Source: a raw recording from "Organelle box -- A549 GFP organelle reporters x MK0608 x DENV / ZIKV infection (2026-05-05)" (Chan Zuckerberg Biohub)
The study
Live A549 human lung adenocarcinoma cells carry one GFP organelle marker and one mCherry virus reporter. Wells receive MK-0608, an inhibitor of viral genome replication, or DMSO vehicle, with dengue, Zika or no virus. With this marker, the listed conditions are uninfected with DMSO (well C2) and uninfected with MK-0608 (well C3), 16 fields each.

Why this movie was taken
It is one field of the uninfected, 30 µM MK-0608 well C3, a drug-without-virus control; nobody selected it for an event. Top left: GFP-TOMM20, mitochondrial outer membrane (maximum projection, perhaps not the full cell depth). Top right: label-free phase, one plane. Bottom left: mCherry pAL40, a dengue infection sensor; from general knowledge, such sensors are anchored in the endoplasmic reticulum and enter the nucleus when cut by viral protease. Bottom right: merge, GFP green, mCherry magenta. Four frames: 0, 6, 12 and 18 h after the first; time of drug addition is not stated. 0.353 µm per pixel. Contrast is fixed, gamma 0.7, and the brightest parts can saturate. Bleaching, drift and focus are uncorrected. Cells may move, divide or detach unseen between frames; fields may overlap.

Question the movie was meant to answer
Without virus but with MK-0608, do mitochondrial shape and distribution, sensor signal and location, or cell number and appearance change over 18 h, and if so how?

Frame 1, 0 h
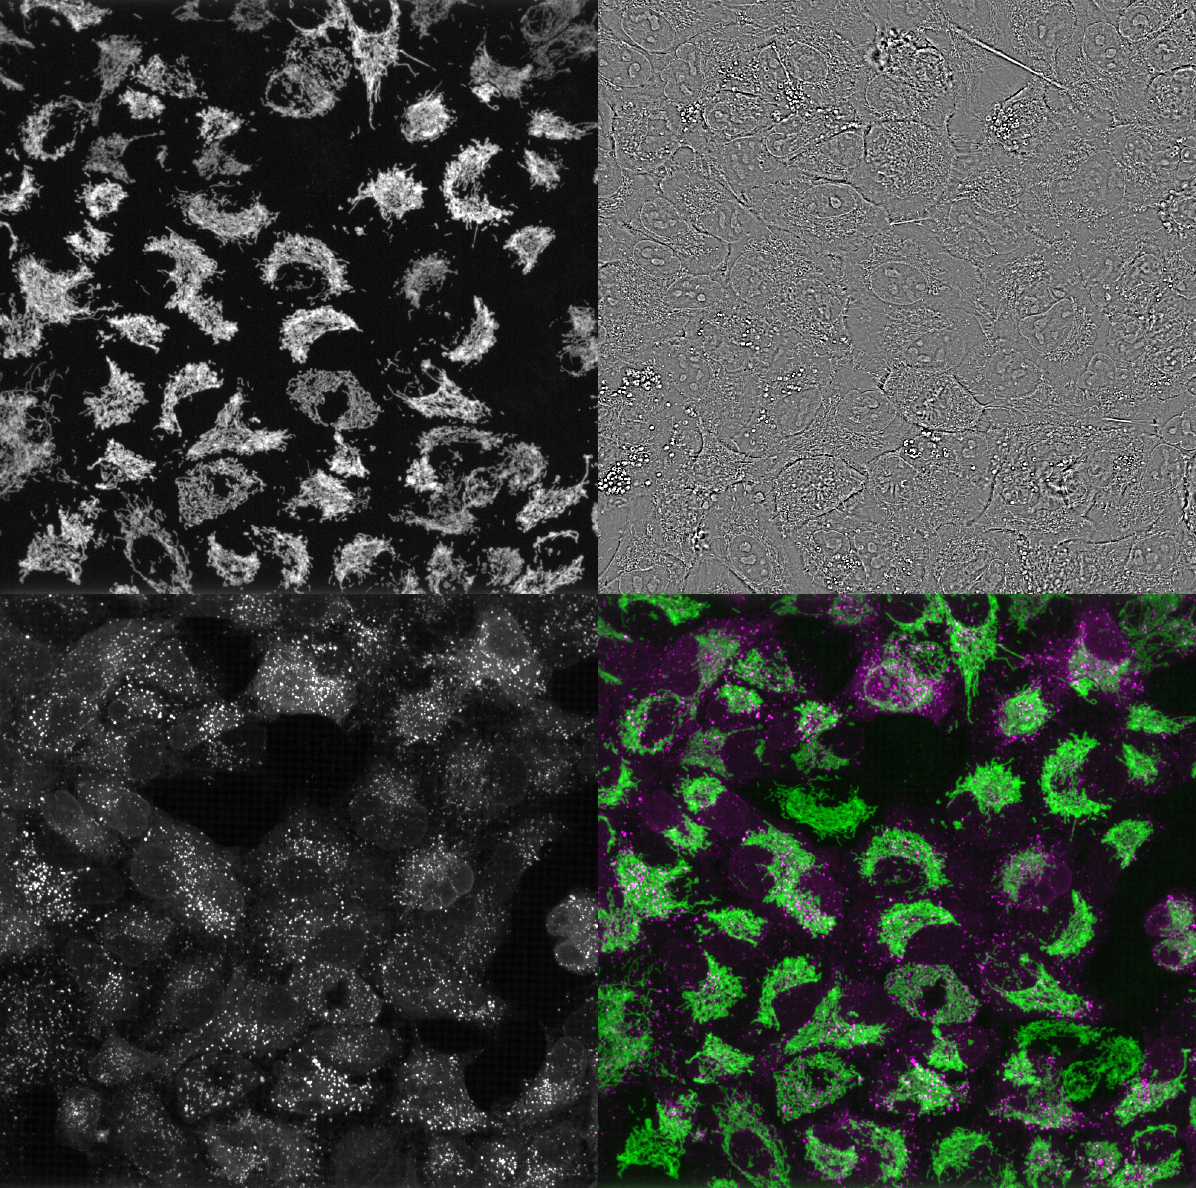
These A549 lung epithelial cells form a nearly confluent, uninfected sheet in which mitochondria fuse, divide and travel along microtubules. GFP-TOMM20 outlines those mitochondria, while pAL40 waits for a dengue protease that should be absent here. MK-0608 is a nucleoside analogue aimed at the viral RNA polymerase. Related 2′-C-methyl nucleotides can be used by mitochondrial RNA polymerase in biochemical assays, and then stop its RNA chain (PMC3499576), so this control asks whether the drug alone disturbs mitochondria, cell health or the sensor.

The interphase mitochondria look intact: most are threads packed into a crescent or cap on one side of the nucleus, probably gathered near the microtubule-organising centre, and widespread fragmentation or swelling is not evident. Two cells with sharply drawn-in borders are instead in mitosis. Their nuclear outline and nucleoli are gone, short bar-like chromosomes lie in the middle, and mitochondria form a loose network around that space, which the sensor also largely avoids. One looks like metaphase; the other could be slightly earlier. So division is under way at the start.

The sensor gives a dim cell-body haze plus many bright puncta, perhaps reporter aggregates or lysosomal mCherry. Faint smooth ovals beside several mitochondrial caps are nuclei containing some signal, a few of them lobed, whereas other nuclei are dark, so nuclear mCherry alone cannot signify infection. Sensor-dark areas are not gaps: phase shows cells there, many without TOMM20 signal either. Because drug timing is unknown, this is a reference state, not necessarily an untreated one.

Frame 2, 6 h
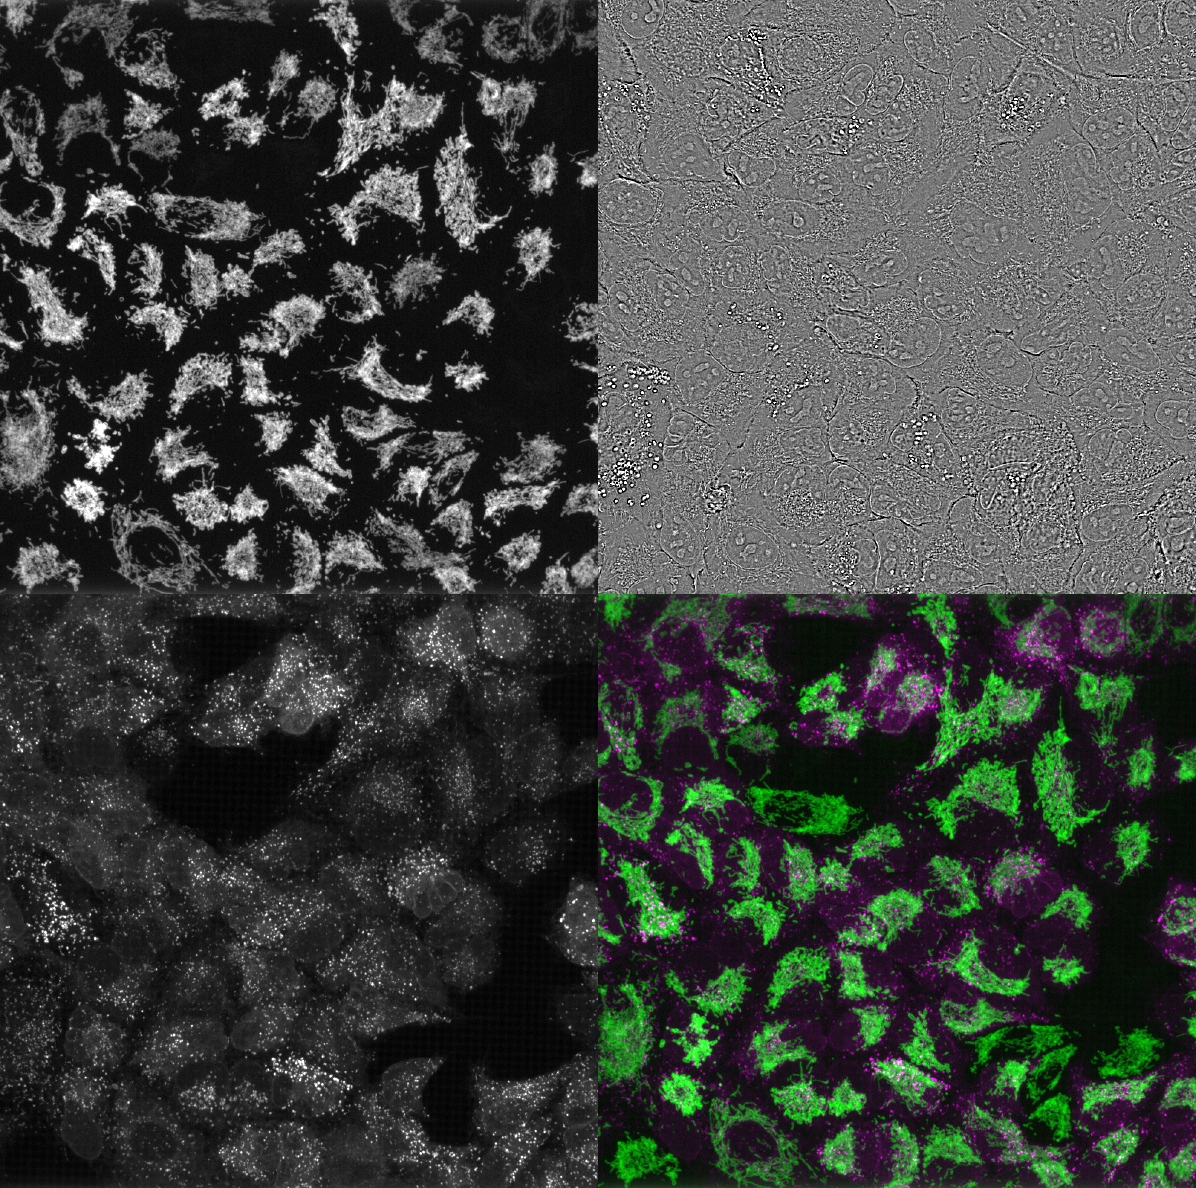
The sheet keeps growing and rearranging under MK-0608, with no field-wide collapse of mitochondria. The two cells that were in mitosis at 0 h are no longer there. At the site of one, two small cells now lie side by side, each with its own nucleus and compact mitochondrial cap, so it has almost certainly divided; the other's daughters cannot be traced with confidence. Separation itself was not caught.

Most mitochondria still cap one side of the nucleus, but many caps look grainier, with shorter pieces and more stray fragments around them. Mild fission is possible, from drug, cell cycle or imaging stress; a focus change could mimic it. Long threads persist in a large cell near the lower edge, so this is not uniform. One cell now has intensely bright, clumped mitochondria. It is lying flat and its nucleus is split into several smooth-walled lobes with nucleoli, faintly outlined by the sensor too, so it is neither rounding for mitosis nor visibly dying. The lobes probably crowd its mitochondria together.

The sensor shows no general move into nuclei. Its puncta are dimmer, the brightest by about a quarter, while the cell-body haze does not fall; uniform bleaching therefore fits less well than turnover or dilution of older puncta. Some TOMM20-positive cells sit in sensor-dark areas, so they express little or no reporter.

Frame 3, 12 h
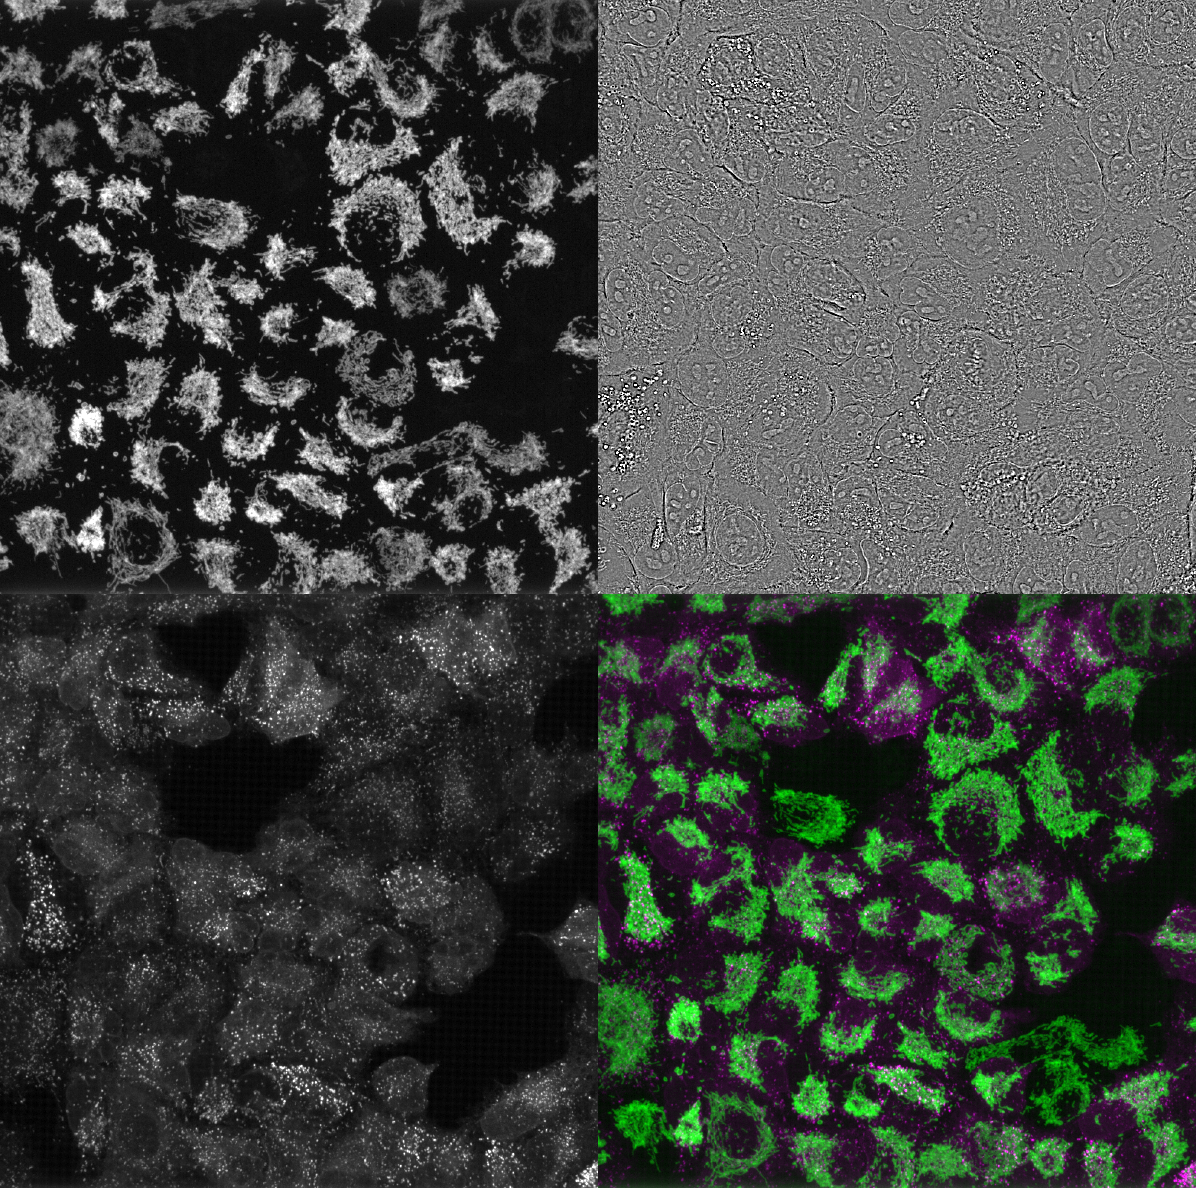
The sheet stays attached and keeps dividing under MK-0608, with clear nuclei and nucleoli in phase and no obvious cell loss. A cell near the centre is now in metaphase: bar-like chromosomes are lined up across it, its nuclear outline has gone, and its mitochondria form a dim, loose network around the plate, which the sensor also avoids. Its dim, looped TOMM20 pattern is therefore mitotic, not a sign of stress.

In interphase cells many caps are made of short, beaded pieces, and TOMM20 outlines a few small rings among the stray fragments. Rings could be looped or swollen mitochondria, but they are few, and beaded caps occur in DMSO fields too, so neither points to the drug. One cell above centre now has a cap opened into a broad arc around its nucleus, while long threads persist in the large lower-edge cell, so the behaviour is uneven.

The intensely bright, clumped cell is now a compact bright patch beside a lobed, clover-shaped nucleus. The same unusual nucleus at the same site makes it very probably the same cell, alive.

The sensor shows no general nuclear shift, and its puncta dim further. Most dense granule clusters lie in cells that carry reporter, so whether reporter load contributes to granules is open.

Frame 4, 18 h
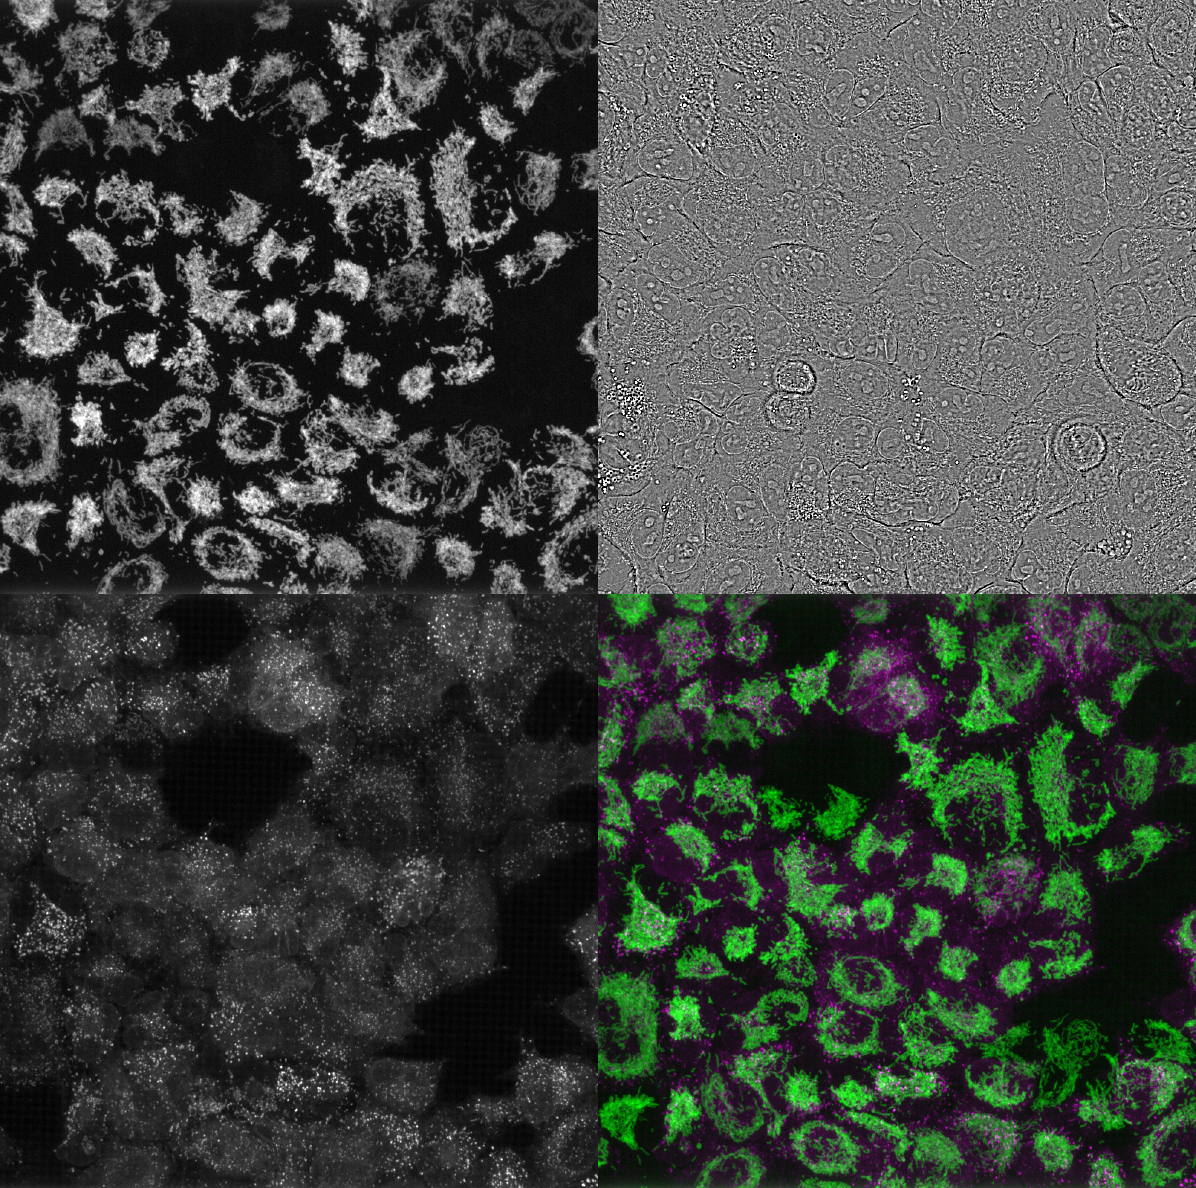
The cells are still cycling under MK-0608. Where the metaphase cell stood at 12 h, two small cells now lie side by side with their own nuclei and compact mitochondrial patches, so it has very probably divided. Two rounded cells, each about 14 µm wide, touch in phase with their own TOMM20-labelled mitochondria, probably daughters late in division. Another cell, about 20 µm wide and in a sensor-dark area, has rounded up and wraps thread-like mitochondria around itself, which fits mitosis or early detachment. At the edge of another sensor-dark area, one cell with a single large nucleus and a broad network has given way to two small nuclei with two smaller patches, both still sensor-poor, so that cell probably divided too.

Several central cells now carry their mitochondria as rings around nuclei that still show nucleoli, so these are interphase cells, probably shifting shape or repositioning mitochondria along microtubules. Threads remain clear. Small TOMM20 rings are still scattered and few, which gives no sign of progressive swelling. The compact bright cell persists, supporting survival.

pAL40 puncta dim further while the haze is maintained, with no general nuclear shift, as expected without viral protease. Over 18 h, mitochondria rearrange without collapse and nuclei become about half as numerous again, so the sheet grows denser through division. DMSO fields show puncta dimming and ring-shaped networks too, so neither needs MK-0608.

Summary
A549 cells continually reshape their mitochondria through fusion, fission and microtubule transport, and redistribute them at division. MK-0608 targets a viral polymerase; without virus, any change would reflect the drug, the culture or the imaging.

At 0 h most cells hold thread-like, TOMM20-labelled mitochondria in a cap beside the nucleus, while two mitotic cells spread them loosely around their chromosomes. By 6 h one of these has been replaced by two adjacent small cells, many caps are grainier, and a flat cell with a lobed nucleus has intensely bright, clumped mitochondria. At 12 h another cell is in metaphase; beaded pieces and a few small rings are visible elsewhere, yet long threads persist. By 18 h the metaphase cell has given way to two cells, several interphase cells surround their nuclei with mitochondria, and touching rounded cells are probably late-division daughters. The bright cell persists, recognisable at 12 h by its lobed nucleus. The pAL40 puncta dim, without general nuclear entry. The sheet stays attached and becomes denser.

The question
The movie answers this partly. Mitochondria do change: caps look grainier at 6–12 h, and more networks encircle nuclei at 18 h, but unevenly and without collapse. DMSO fields also contain beaded caps and many encircling networks, the latter from 0 h, so neither is specific to MK-0608; a small difference in mitochondrial length remains untested. The sensor's summed puncta signal falls by about a third over 18 h here, and by about 40% in each of three DMSO fields, so the dimming does not need the drug. The cell-body haze does not fall, which favours turnover or dilution of older puncta over uniform bleaching. There is no general nuclear shift, although some nuclei contain faint signal from the start. Cell number rises: a rough hand count of nuclei goes from about 65 to about 95, with mitoses at 0 and 12 h and rounded cells at 18 h, so MK-0608 does not stop division. Whether it slows growth is unanswered, because the DMSO fields began sparser, each condition is one well, and the time of drug addition is unknown.

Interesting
1. *Loose, dim mitochondrial networks mark mitosis.* Spread networks in two cells at 0 h and one at 12 h surround chromosomes that have no nuclear envelope around them, and two of the three sites hold side-by-side daughters six hours later. In other human cells mitochondria lose their contacts with microtubules in metaphase (PMC11076292), which could explain the even spread. The ring-shaped networks at 18 h surround intact nuclei and are a different state. Confidence is high for the two clear metaphases, moderate for the third. Imaging every few minutes with a chromosome dye would test it.

2. *Sensor-dark patches persist.* They are occupied by cells, many lacking TOMM20 signal too, so fluorescence alone undercounts the sheet. One TOMM20-positive cell there is probably replaced by two sensor-poor daughters at 18 h. Heritable silencing or reporter loss could explain this, and would hide infection in those cells. Persistence is fairly certain, inheritance less so. Lineage tracking and sorting dark cells for regrowth and reporter sequencing would test it.

3. *Some cells are rich in granules.* A left-edge cell keeps large granules and a dim, broad mitochondrial network throughout. Granule-rich cells also occur in DMSO fields, so the drug is not required. The granules may be lipid droplets, lamellar bodies or lysosomes, possibly in a stressed cell. Their identity is a guess; lipid and lysosome dyes would test it.

